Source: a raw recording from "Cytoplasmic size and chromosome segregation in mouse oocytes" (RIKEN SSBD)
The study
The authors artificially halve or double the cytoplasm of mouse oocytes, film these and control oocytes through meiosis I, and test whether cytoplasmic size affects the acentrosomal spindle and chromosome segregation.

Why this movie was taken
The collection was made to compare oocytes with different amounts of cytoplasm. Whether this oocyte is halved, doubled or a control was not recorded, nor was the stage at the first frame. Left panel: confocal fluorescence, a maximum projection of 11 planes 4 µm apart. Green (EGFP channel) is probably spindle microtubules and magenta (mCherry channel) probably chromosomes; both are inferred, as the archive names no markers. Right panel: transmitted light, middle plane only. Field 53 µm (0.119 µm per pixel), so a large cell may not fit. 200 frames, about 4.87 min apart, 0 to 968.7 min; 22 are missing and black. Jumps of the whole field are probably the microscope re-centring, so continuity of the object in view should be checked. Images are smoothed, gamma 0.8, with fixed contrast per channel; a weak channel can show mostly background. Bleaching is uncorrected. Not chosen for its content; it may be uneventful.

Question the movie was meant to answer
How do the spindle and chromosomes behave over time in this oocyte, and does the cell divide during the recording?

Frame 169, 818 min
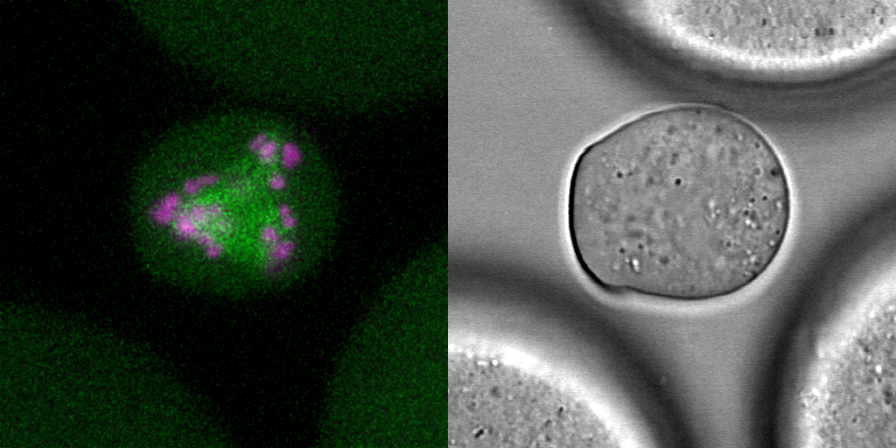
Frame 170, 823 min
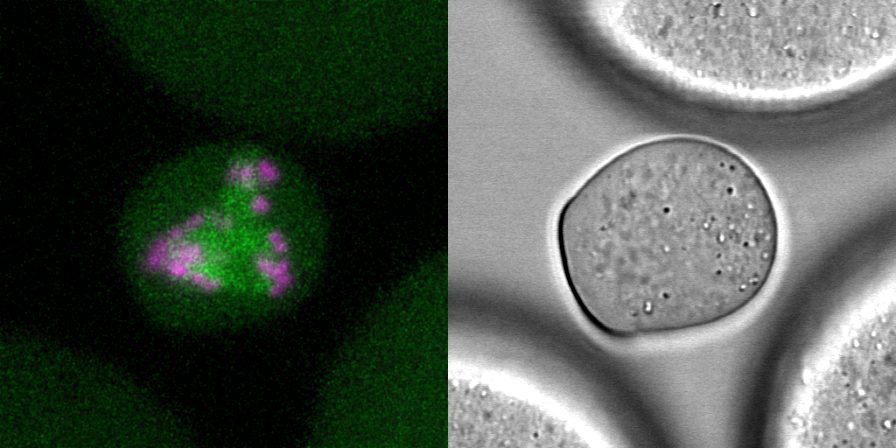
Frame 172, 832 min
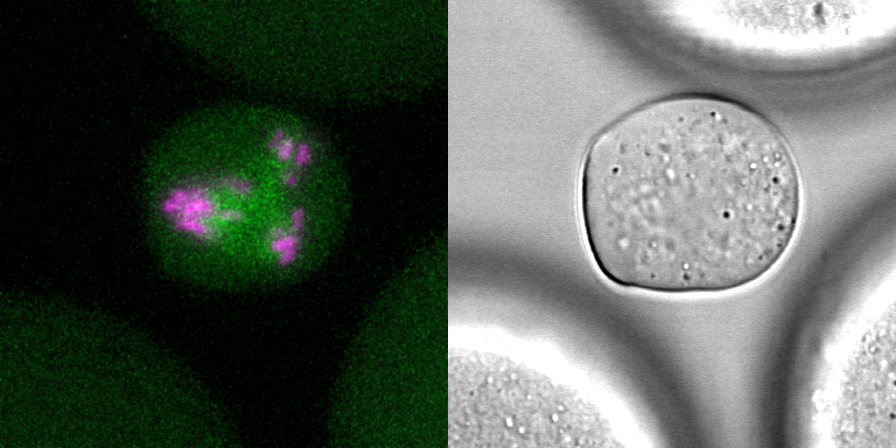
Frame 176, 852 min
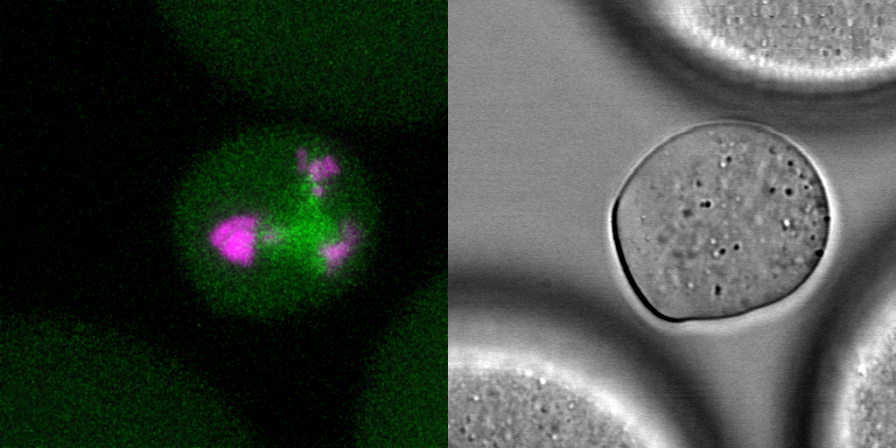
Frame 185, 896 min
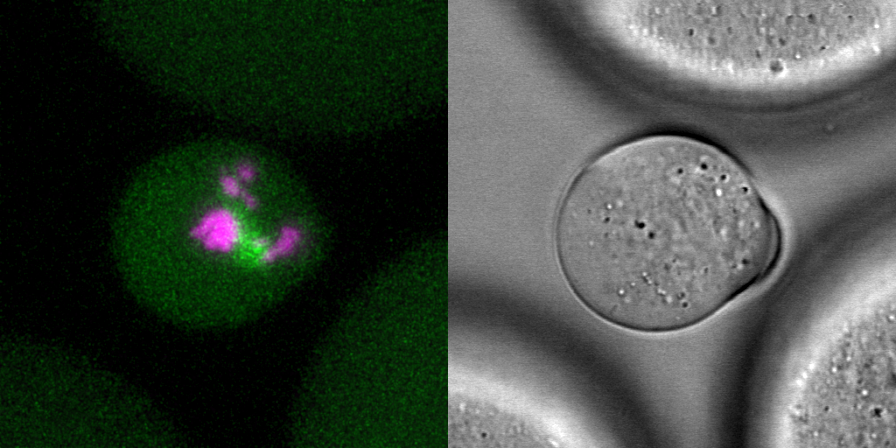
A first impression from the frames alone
Contractile cortical cap switches sides after its chromosomes withdraw, forming anew over a different chromosome group. Seen: the bulge persists beside the nearest chromosome group through 813-881 min. The large mass moves inward from about 866 min, the opposite cortex becomes pointed by 886 min while the old bulge still exists, and by 896 min only the new cap, over a smaller group, remains. Known: chromatin induces an actomyosin cap in mouse eggs (PMC3179692). Inference: this may be a natural test of whether chromatin proximity is needed to maintain the cap. The overlap of old and new caps argues against simple rolling, and the delay between withdrawal and relaxation could report how long cortical polarity lasts.

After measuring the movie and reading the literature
A small egg-derived cell's surface bulge switches sides
In one small cell beside a mouse egg, a clear surface bulge faded on one side and another appeared on the opposite side, shortly after the largest chromosome clump moved inward in the image; the cause, and how much the cell tilted, cannot be settled from this recording.

The switch of sides is visible, but two things needed for the mechanism are missing: depth of the chromosomes and any cortical marker. Chromosomes are seen only as a projection of planes 4 um apart, and the cell edge in one plane. I tried to show that the chromosome mass stayed in that plane from its transmitted-light texture; the control failed, as ordinary cytoplasm looks the same.

The object is not the oocyte filmed first. A separate small cell with its own spindle is at the field edge by 565 min, and the view shifts to it after the main oocyte divides. It is about 25 um across and may be a neighbour's polar body or a nucleated fragment. Near 823 min its chromosomes separate into three groups, without completed division.

In this 1 cell, 1 switch was seen. The granule-poor bulge lay left, beside the largest mass. From 867-871 min that mass moved inward in projection, from about 4 to 8 um from the edge. Left curvature fell from 1.83 to the no-bulge level by 896 min, apart from one higher value at 901, while the right rose from 1.28 to 2.25 by 891. Both deformations coexist in frame 183 at every smoothing tried, in frame 184 only at some; the right-hand onset is uncertain by 10-20 min. Granules then swapped: the right emptied from 28% to 11% at 896-901 min, and the left refilled to 30% by 915, at all three thresholds.

Simple rolling of the old bulge to the right is unlikely: in-plane turning was small and no rigid solution carried the left pole there. A partial out-of-plane tilt is not excluded. It could both hide the old bulge and imitate the chromosome withdrawal. The granule zones staying in place after the mass had moved is evidence against it, not proof.

The favoured reading, about 45%, is known chromatin-dependent polarity. The nearest opened work, PMC8448345, shows caps over each DNA cluster whose strength follows proximity, and retraction of one protrusion. What remains new is one apparent sequential switch in a small cell.

Evidence against: of three displacements of the bulge in this cell, one fits. Another was whole-cell turning (730-784 min). In the last, the bulge moved to the top and left with the main mass about 6 um away and a small spot nearer the other side. Small groups had also lain near the right cortex from 842 min with no bulge. Competition, chromatin dose, late cytokinesis or an independent bulge all remain possible. No other movie repeats it; the one comparable small cell did not enter anaphase in the frames viewed. The source paper was not available. I score it low.

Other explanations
1) Partial out-of-plane tilt that hides the old bulge and brings a previously unseen second bulge into the plane, also mimicking the mass withdrawal: about 30%. For: single plane, defocused double edge on the right at 891-896 min, free rotation earlier. Against: the left zone stays granule-poor and the right granule-rich to about 896-901, after the mass has already reached the centre in projection; a dark granule appears to accompany the mass at its edge in the middle plane (by eye only). 2) Late aborted cytokinesis or polar-body-like extrusion: about 20% as main driver. For: bulge over a chromosome group with flattened flanks. Against: about 60 min after separation at about 823 min. 3) Bulge or bleb moving independently of chromatin: about 20%. For: no bulge over near groups earlier, and the later moves. Against: timing after the mass movement, one event. 4) Rigid roll carrying the same bulge across: about 5% for 867-901 min; it does explain 730-784 min, where bulge and fluorescence turn together by about 100 degrees. 5) Squeezing by neighbours: about 5%. Rivals overlap, so figures need not sum to 100.

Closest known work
Nearest: PMC8448345 (opened, passages). In anaphase II mouse oocytes the polarised cortex splits into two domains, one over each DNA cluster; F-actin level follows proximity, and one protrusion retracts. Same: opposed protrusions over separate chromatin clusters and retraction of one. Differs: large activated egg, bipolar anaphase, F-actin imaged. PMC3690527 (opened, passages): Ran-dependent Cdc42 cap; reduced polarity after spindle detachment (7 of 18 eggs, under Cdc42 inhibition); polarity over chromatids in the second polar body. PMC3179692 (opened, passages): chromatin-induced caps, myosin-dependent protrusion, distance-dependent furrows. PMC6168559: abstract only. Left as new: one apparent sequential switch to the opposite side, over a smaller group, in a small cell with a three-way separation.

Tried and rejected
Transmitted-light texture of the mass as proof that it stayed in plane: failed its control and is withdrawn. Whole-cell granule correlation: weak, 0.05-0.19. Patch matching: mostly 0.2-0.5, not reliable. First granule map saturated by a low threshold; replaced. Circle-fit bulge height: inconsistent, and it gave left values of +2 to +3.5 um even when no left bulge was visible, so it did not support the switch. Fluorescent outline: too blurred for the shoulders. Contours fail along the top in frames 155, 163, 171, 178 (neighbour's shadow), so top curvature was not used. The forced-rotation search returned no admissible solution, only its starting value.

